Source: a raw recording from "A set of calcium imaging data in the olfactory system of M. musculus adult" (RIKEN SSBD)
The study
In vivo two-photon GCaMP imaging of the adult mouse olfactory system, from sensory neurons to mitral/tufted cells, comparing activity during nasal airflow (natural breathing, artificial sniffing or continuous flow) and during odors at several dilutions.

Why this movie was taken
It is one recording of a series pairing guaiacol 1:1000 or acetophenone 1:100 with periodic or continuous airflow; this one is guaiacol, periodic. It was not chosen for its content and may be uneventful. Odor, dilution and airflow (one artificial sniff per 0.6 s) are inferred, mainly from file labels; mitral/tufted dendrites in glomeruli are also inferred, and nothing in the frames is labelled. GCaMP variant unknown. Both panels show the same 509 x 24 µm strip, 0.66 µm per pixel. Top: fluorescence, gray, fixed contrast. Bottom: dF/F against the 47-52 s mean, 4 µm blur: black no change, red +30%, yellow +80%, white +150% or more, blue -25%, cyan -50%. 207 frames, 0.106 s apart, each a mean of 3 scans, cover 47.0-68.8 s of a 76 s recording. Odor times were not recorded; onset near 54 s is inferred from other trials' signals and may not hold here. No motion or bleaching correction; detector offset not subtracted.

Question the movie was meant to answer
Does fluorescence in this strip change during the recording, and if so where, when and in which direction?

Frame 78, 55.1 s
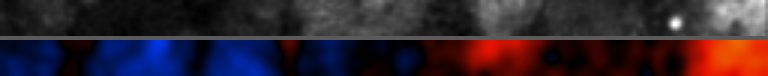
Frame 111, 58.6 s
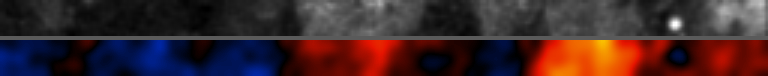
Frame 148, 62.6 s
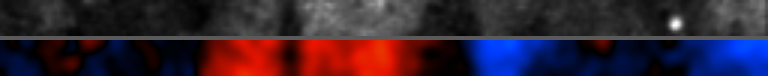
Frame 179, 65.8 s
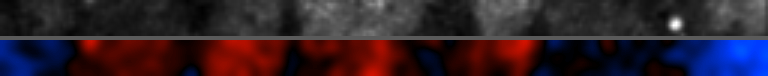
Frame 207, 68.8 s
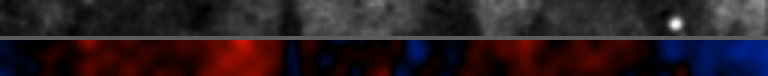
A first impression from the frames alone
Delayed step in calcium at the probable end of the odor: the central glomerulus jumps to a high plateau for about 3.4 s. Seen: the kymograph through the central glomerulus shows modest sniff-paced peaks from about 55.7 to 60.5 s. Within one or two frames near 60.8 s it steps to the highest level of the movie, holds until about 64.2 s, then falls through its mean. The neighbour, at or below its mean during the odor, turns positive at the same time. My notes record the step within about 0.3 s of the first responder falling silent, and also in a repeat trial. Inference: release from lateral inhibition, an odor-off input, or unmasking of excitation already present. Offset responses are known in the bulb, so the novel parts are the abrupt onset and the plateau.

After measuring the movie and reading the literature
Glomerulus jumps up when the odor stops
In three of three guaiacol trials, apparently from one mouse, one glomerulus of the olfactory bulb rose within about one sniff of the apparent end of the odor to a high calcium level and then decayed over about five seconds; the cause was not tested.

In three of three guaiacol trials from what is probably one mouse, one glomerulus rises when odor pulsing apparently ends. No acetophenone trial (0 of 3) shows a comparable step. What causes it is untested: train length never varies, sensory terminals were not imaged and inhibition was not blocked.

In movie 95 the central glomerulus averages +0.18 dF/F during odor and climbs from 0.29 to 0.72 between 60.75 and 61.07 s. The one-cycle rise at offset is 0.43, 0.41 and 0.35 in the three trials, against at most 0.18 elsewhere before or during odor. It is a decay with sniff ripple rather than a plateau, reaching about zero by 66 s. The neighbour differs: suppressed during odor, it then shows enlarged sniff responses to the end.

Display and averaging are unlikely causes. Averaging three scans blurs timing by about 0.1 s but cannot create a step lasting seconds; the 47-52 s reference only scales it; the excerpt starts well before odor. The strip shows one thin band, and out-of-focus light from the pulsed glomerulus does reach the D-E gap, but with the opposite sign.

During odor the central glomerulus runs opposite to the pulsed one in all three trials, with a dip at 24 of 24 interior pulses. Under continuous airflow (94) it dips at the first pulse, rises to 0.56-0.88 in the gaps and is then held at 0.72-0.88 for two cycles after the last pulse. There, 6 of 9 gap peaks reach 90% of the post-odor mean. This suggests excitation already present and unmasked when suppressing pulses stop, the first reader's third option.

Several measurements oppose that reading. Under periodic airflow 0 of 18 gap peaks come that close; one must assume that sniff-driven excitation returns on top. The informative first-pulse dip is seen in 1 of 3 trials. A delayed excitation with a slow tail and no suppression fits 94 nearly as well (R2 0.76 against 0.78), missing only the dip. The neighbour fits rebound better. Suppression could also sit in the sensory input, since glutamate imaging found most suppression mirrored there (PMC8059884).

The nearest known result is PMC13066794: persistent OFF responses opposing ON responses in mitral/tufted glomeruli, with release of inhibition suggested. OFF cells following odor duration are also known (PMC3578271). The likely source paper could not be read. What remains new is narrow: in one trial of one glomerulus, the off level is already reached between odor pulses and persists without sniff pulses.

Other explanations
1. Pulse-locked suppression and persistence both in sensory input (about 25%). For: PMC8059884 found MT-cell calcium suppression nearly always mirrored in glutamate, and some glutamate signals return slowly after odor. Against: nothing here; sensory terminals not imaged.

2. Delayed excitation by each pulse with a slow tail, no suppression (about 15%, raised after). For: at 0.6 s period antiphase equals a 0.3 s delay; nonnegative kernel R2 0.76 against 0.78 signed. Against: it cannot make the -0.29 dip in 94. A kernel limited to 1.1 s fails (R2 below 0; predicts 0.00 at 62-65 s against 0.64 seen), so a slow component is needed either way.

3. Post-inhibitory rebound or gain increase (about 8% for D; the likelier account for C). Against for D: in 94 it is raised 0.56-0.88 in all 9 gaps, before odor end. For: in 95 and 96 the post level exceeds all gap peaks.

4. Pressure or valve artefact (about 1%). Against: 0 of 3 acetophenone trials; in 91 and 92 D falls (0.00 to -0.22; 0.07 to -0.16), in 89 it returns from -0.16 to 0.04.

5. Motion, focus, bleaching, scaling or averaging (under 1%). Against: checks. Spill from F is present beside D (D-E gap against F r = 0.90, 0.76, 0.45) but has the opposite sign to D; all six subregions of D in 94 give r = -0.89 to -0.91.

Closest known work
Nearest, opened: PMC13066794. MT dendrite two-photon imaging in awake mice. Same: glomerular OFF responses anticorrelated with ON responses and persisting long after odor; release of odor-evoked inhibition suggested, rebound mentioned. Different: 5 s odor, free breathing; the passages read do not describe pulse-by-pulse antiphase or airflow type. Left as new: in 1 of 3 trials (94) the post-odor level already appears in the gaps between pulses, and persists without sniff pulses.

PMC3578271 (opened): juxtaglomerular OFF cells whose latency follows odor duration; single interneurons with dye.
PMC8059884 (opened): suppression mirrored in glutamate, slow post-odor returns; supports the sensory rival.
PMC3610170 (opened): apparent offset responses from sniff bursts in awake mice; here sniffing is artificial.
PMC11908152 (opened): excited and suppressed MT glomeruli side by side; no offset step in passages read.
PMC8127944 (opened): MT glomeruli following plumes; offset excluded from analysis.
PMC7335155 (opened): antagonism in sensory neurons; no offset result in passages read.
PMC12506969 (opened): used for its description of the likely source.
PMC3761593 (Patterson 2013, 'odor afterimage'): could not be opened; title only, from a check.

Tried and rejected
- Motion, focus, saturation, repeated frames: rejected.
- General response to odor shut-off: rejected, 0 of 3 acetophenone trials show a comparable step.
- Spill from F: present in the D-E gap but of opposite sign to D.
- Need for sniff pulses: rejected, present under continuous airflow.
- Fixed time in the recording: in 96 both onset (first F peak 55.15 against 54.73 s) and step (61.18 against 60.86 s) are later. Train length is constant, so this does not separate offset from onset.
- Flat 3.4 s plateau: rejected in 95.
- Claim that gap peaks equal the post-odor level in general: rejected, 1 of 3 trials.
- Delayed excitation alone: not rejected; only its version without a slow tail fails.

